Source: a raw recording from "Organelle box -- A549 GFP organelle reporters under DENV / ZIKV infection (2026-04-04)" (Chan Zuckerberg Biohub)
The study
Live A549 human lung adenocarcinoma cells, each well carrying one GFP-tagged organelle marker, were imaged in 3D every 6 h on a spinning-disk confocal, either uninfected, dengue-infected or Zika-infected.

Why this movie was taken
It is one field of many in a systematic collection comparing organelles across the three conditions, and was not chosen for what it shows. This is dengue well A2; other fields cover the same well, uninfected well A1 and Zika well A3. Left: GFP-tagged LAMP1 (lysosome marker), an archive maximum projection that may not span the cells' whole depth, shown with gamma 0.7 and fixed contrast; the brightest parts can saturate. Right: label-free phase reconstructed from brightfield, one plane. No channel reports which cells are infected. Scale 0.352 µm per pixel (each panel about 210 µm wide). Five frames, at 0, 6, 12, 18 and 24 h after the first; filming began a few hours after virus was added, exact time and dose not given. Cells can move, divide or detach unseen between frames. No correction for bleaching, drift or focus was added. Fields of one well may overlap and are not independent replicates.

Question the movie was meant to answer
Do the LAMP1 signal, and the cells' shape, number and arrangement, change over 24 h in a dengue-exposed well, and if so how does this compare with the uninfected and Zika wells?

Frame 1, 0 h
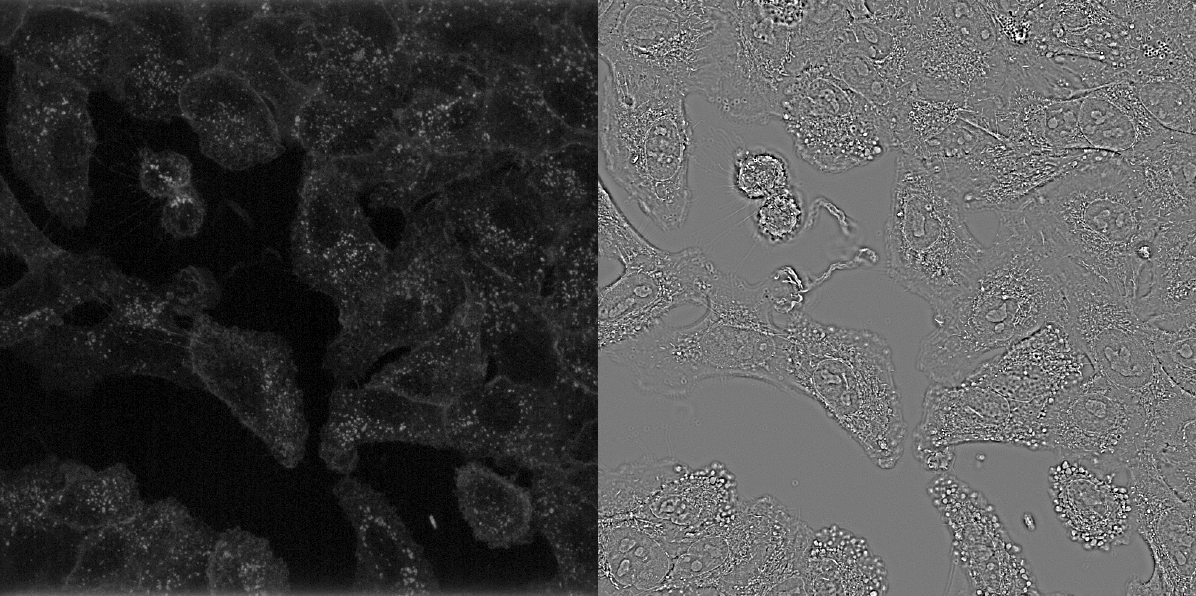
A549 cells, an epithelial line from lung adenocarcinoma, are growing here as a sheet with open gaps, and their lysosomes are tagged through LAMP1, a heavily glycosylated protein of the late endosome and lysosome membrane. LAMP1 reaches lysosomes through the Golgi, partly by way of the cell surface, which probably explains the faint signal along cell edges and thin fibres. Motors carry lysosomes along microtubules, so their position and number reflect trafficking, nutrient state and degradative load. From other work, dengue enters by endocytosis, fuses from acidic endosomes and replicates on remodelled ER membranes; the experiment asks whether lysosomes and cell survival shift as that proceeds.

At this first time point, already hours after virus was added, most cells look healthy: they are flat and spread, with clear nuclei and nucleoli, and carry scattered LAMP1 puncta, in some cells gathered to one side of the nucleus. Several cells are packed with round refractile granules, possibly lipid droplets or vacuoles, that cannot be assigned to infection. In the gap, two small round cells touch, with retraction fibres and LAMP1 puncta concentrated near their contact. They are probably daughters finishing division, although rounding from stress is possible. Nearby shrivelled material may be cell remnants. Nothing yet identifies infected cells.

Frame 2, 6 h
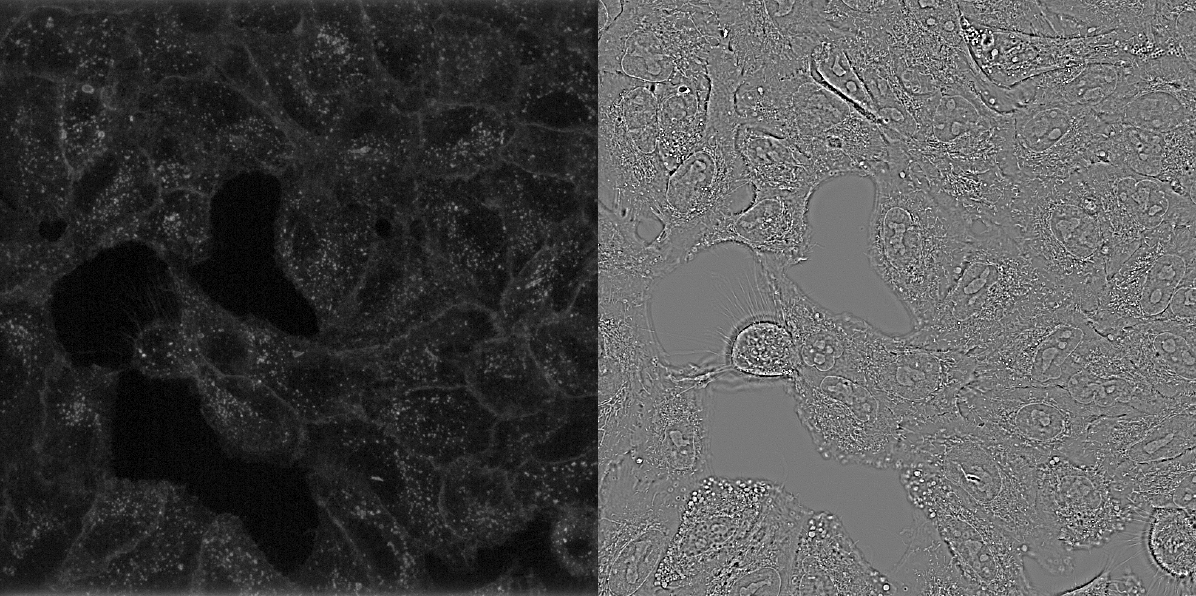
The A549 cells are closing the sheet: cells bordering the gaps have spread or moved inward, splitting the open space into smaller, smooth-edged holes and cutting it from about a fifth of the field to about a tenth. More cells now share borders outlined by faint LAMP1, probably the small surface pool seen doubled where two membranes meet.

The touching round pair and the shrivelled material are gone from the gap, and small flat cells now lie near that spot, one with a compact LAMP1 cluster beside its nucleus. This fits daughters that respread after division, though six hours is too long to trace them. Two other cells, each beside a gap and one cut off by the field's corner, are now domed with fans of retraction fibres. Neither shows a nuclear outline or nucleoli, and the corner cell's lysosomes ring a LAMP1-free centre, as expected when chromosomes and spindle occupy the middle. Both are probably in mitosis; early detachment is possible.

Lysosomes remain mostly discrete puncta, without an obvious sheet-wide change in brightness or position. Fewer cells look packed with refractile granules, though the single phase plane may miss some. Gap closure outweighs any visible loss so far, and no dengue effect can be identified.

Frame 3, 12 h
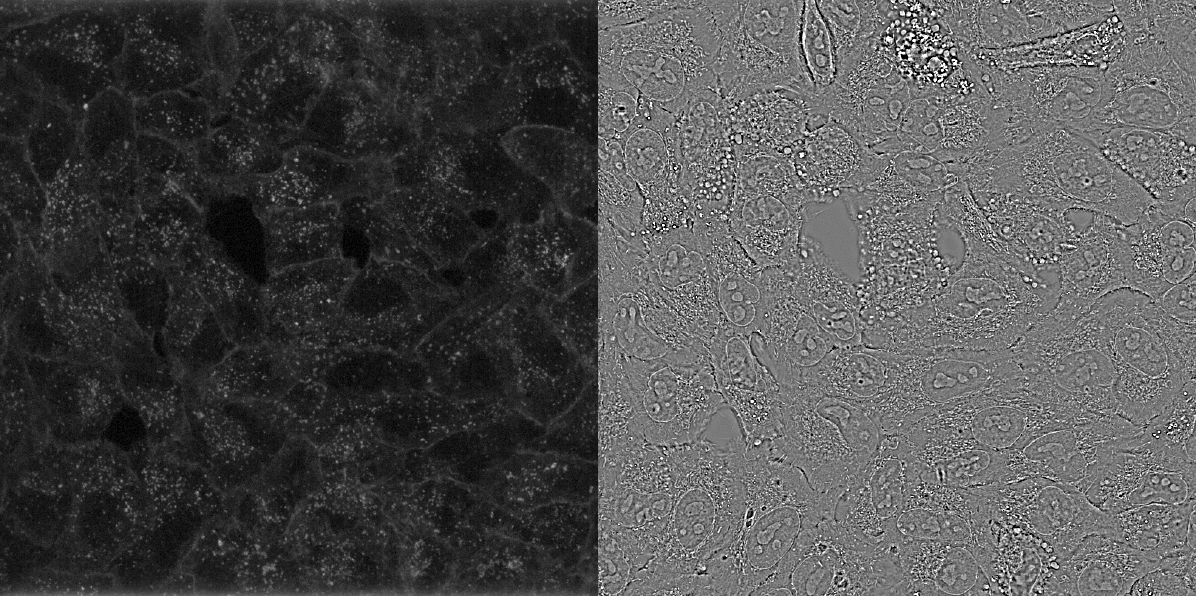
The A549 sheet is now nearly confluent: cells have spread, moved or divided into the large gaps, leaving only a few small holes between neighbours. Faint LAMP1 outlines run through what was open space, where flat cells with clear nuclei and nucleoli now meet. Neither cell that was round at 6 h is still round, and flat cells occupy both sites. This favours mitosis and respreading over death, although detachment and replacement by neighbours would look the same at this interval.

Refractile granules are again conspicuous in several cells, including one near the top edge crowded with large, droplet-like bodies, so the apparent drop at 6 h was not a lasting trend. They are probably lipid droplets or vacuoles. They have no obvious bright LAMP1 counterpart, which argues against a large build-up of swollen lysosomes, though the two views sample different depths. Lysosomes elsewhere remain scattered or loosely perinuclear puncta. Stress or infection could explain the granular cells, but neither is shown.

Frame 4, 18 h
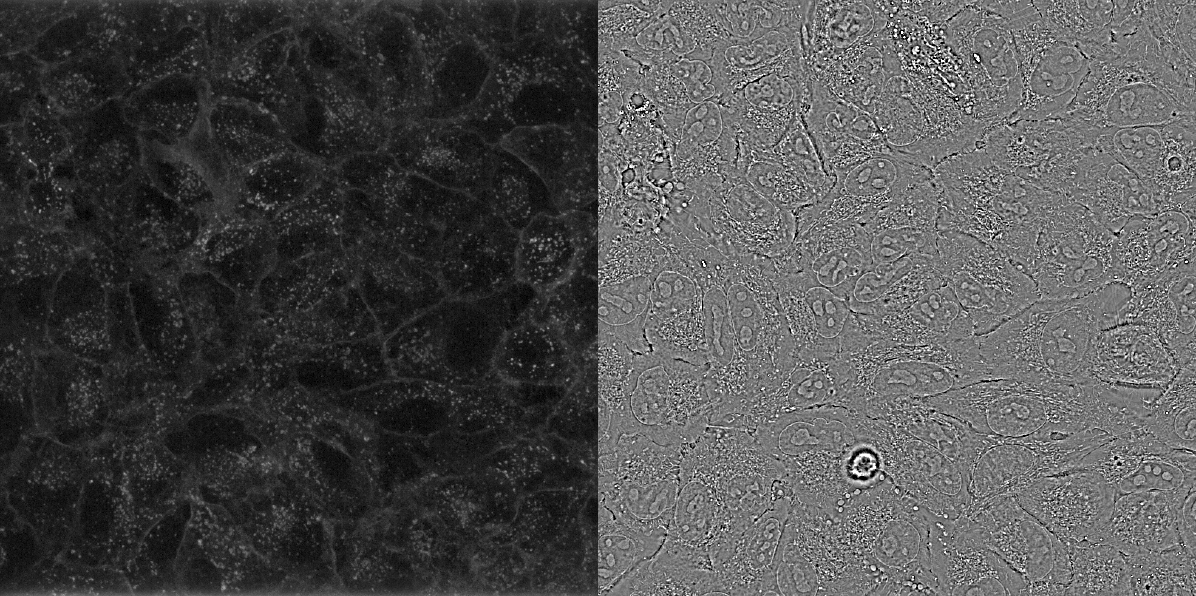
The A549 sheet has closed almost completely: flat cells now cover the holes that remained at 12 h, through spreading, movement, division or some mix of these. The dark LAMP1 ovals that remain mostly match nuclei, which lysosomes do not enter. LAMP1 outlines more borders, and hazy patches lie between some cells, probably where surface membranes overlap or stand upright as the cells crowd.

Lysosomes remain discrete puncta, many gathered beside nuclei, with no obvious sheet-wide swelling or brightening. Two cells near the right edge hold brighter puncta inside rounded LAMP1 outlines, but they differ. The upper one is still flat, and its bright lysosomes lie in a granular patch beside nuclei, much as they did at 12 h, so it is probably a lasting variation between cells. The lower one has domed up where a flat cell with a clear nucleus lay before; it no longer shows a nuclear outline, and its puncta ring a dark centre. It is probably rounding up for mitosis inside the closed sheet, although early detachment could look similar.

At the left edge, a cell or remnant holds dense granules and vacuoles, with a few bright LAMP1 puncta nearby, suggesting local degeneration. A small round body about 11 µm across, without a clear LAMP1 counterpart, may be a detached cell or debris. Neither can be tied to dengue, and loss this limited has not opened the sheet.

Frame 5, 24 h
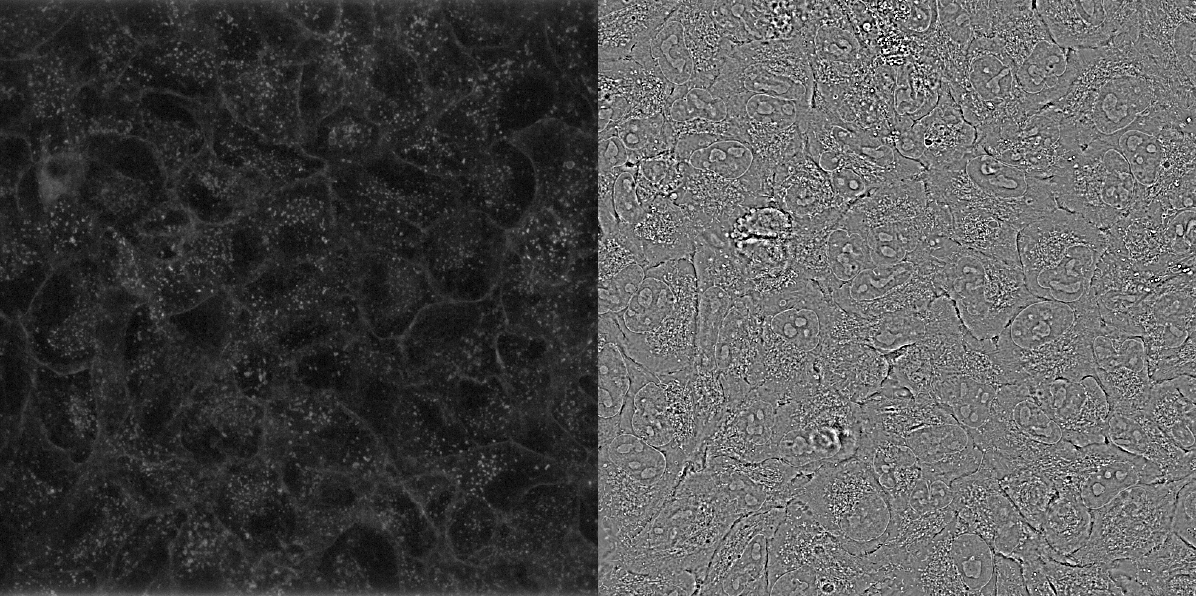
The A549 sheet stays confluent while its cells become packed more tightly and keep rearranging, with only thin, sharp-edged clefts between neighbours. About 70 nuclei or compact cell bodies can now be made out, against just under 40 at 0 h, so cell number has nearly doubled, probably mainly by division, though cells entering the field would also add to it.

At the left edge, flat cells with clear nuclei have spread over much of the granular, vacuolated cell's site, but a small compact cell with a granular rim remains there. It carries the strongest diffuse LAMP1 haze nearby, around a dark oval. It is probably the same cell or its remnant, shrunken and rounded, although a newcomer or a cell with high LAMP1 expression is possible. Of the two cells near the right edge, the upper keeps its bright puncta, while flat nucleated cells occupy the site of the domed lower one, which fits completed division.

A new dense, ruffled body in the left-centre of the sheet has two abutting lobes with a straight cleft between them; it may be a dividing pair, dying cells or debris. Another near the former round body's position may be the same debris. Neither has a strong LAMP1 accumulation.

Elsewhere lysosomes remain scattered or perinuclear puncta, without clear sheet-wide swelling, clustering or brightening. Over 24 h, this field shows growth and gap closure outweighing scattered loss, and nothing in it identifies which cells are infected.

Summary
A549 cells grow as an adherent sheet, spreading into free space and rounding up to divide. LAMP1 marks their late endosomes and lysosomes, which motors distribute along microtubules, plus a small surface pool. From other work, dengue enters through endosomes, fusing in late ones (PMC2951369), and replicates on ER membranes, so effects on lysosomes could be indirect.

At 0 h, already hours after virus was added, gaps took up about a fifth of the field between mostly flat, healthy-looking cells, and a touching round pair was probably finishing division. By 6 h the open area had halved, and two other cells were domed with retraction fibres and no nuclear outline. By 12 h only about 1% was open and flat cells occupied both rounding sites, favouring mitosis over death. The sheet had closed by 18 h, when another cell domed up inside it, and stayed closed at 24 h, with LAMP1 outlining many borders. A granular, vacuolated cell at 18 h, a compact granular cell at its site at 24 h, and dense bodies suggest scattered loss. Lysosomes remained scattered or perinuclear puncta throughout; one cell kept an unusually bright cluster from 12 to 24 h.

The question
Cell number and arrangement clearly changed: open islands became a closed sheet by 12 to 18 h, and nuclei or compact cell bodies counted by eye rose from just under 40 to about 70. Cells became more crowded without a sheet-wide change in shape. LAMP1 puncta changed little: their density over cells rose from about 63 to 72 per 1000 µm², their typical contrast stayed level, and the signal between them rose by roughly a tenth, as crowding alone could produce.

Two uninfected fields, a second dengue field and two Zika fields give a limited comparison. Gaps closed in all of them. The uninfected fields began more open (about 35 to 40%, against about 20%) and ended about 0 to 4% open, so closure was not visibly slower after dengue. Puncta density at the start was slightly lower in the uninfected fields (50 and 57 per 1000 µm²) and fell to 31 in one but stayed near 55 in the other; the second dengue field and both Zika fields stayed near 61 to 69. The uninfected fields differ this much from each other, and started sparser, so the difference cannot be assigned to virus. Rounding cells and granule-packed cells also occur without virus. No dengue-specific change was found, but with one well per condition, no infection marker and a projection that may miss depth, this cannot separate resistance, low infection or a late effect.

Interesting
1. Cells packed with refractile bodies often border free space at 0 and 6 h, and some persist inside the sheet at 12 h. Sparse contacts or stress might favour lipid droplets or vacuoles; some peripheral bodies could be blebs. Such cells also appear in uninfected and Zika fields, so dengue is not required, but the link to free edges is tentative. Lipid dye, a membrane dye and viral antigen staining, scored against distance to an edge, would test it.

2. LAMP1 puncta concentrate near the contact between the round pair at 0 h. Lysosomes may gather near the bridge between daughters, or the puncta may simply be projected over one another. Confidence is low from one pair; minute-scale 3D imaging with tubulin and midbody markers would test it.

3. The vacuolated left-edge cell at 18 h gives way by 24 h to a compact, granular-rimmed cell with diffuse LAMP1 among flat neighbours. A dying cell may shrink while neighbours spread over its site, masking death in confluence measurements; a rounded survivor or an unrelated cell would look similar. Nuclear tracking with a caspase reporter and a membrane-integrity dye, in infected and uninfected wells, would test it.

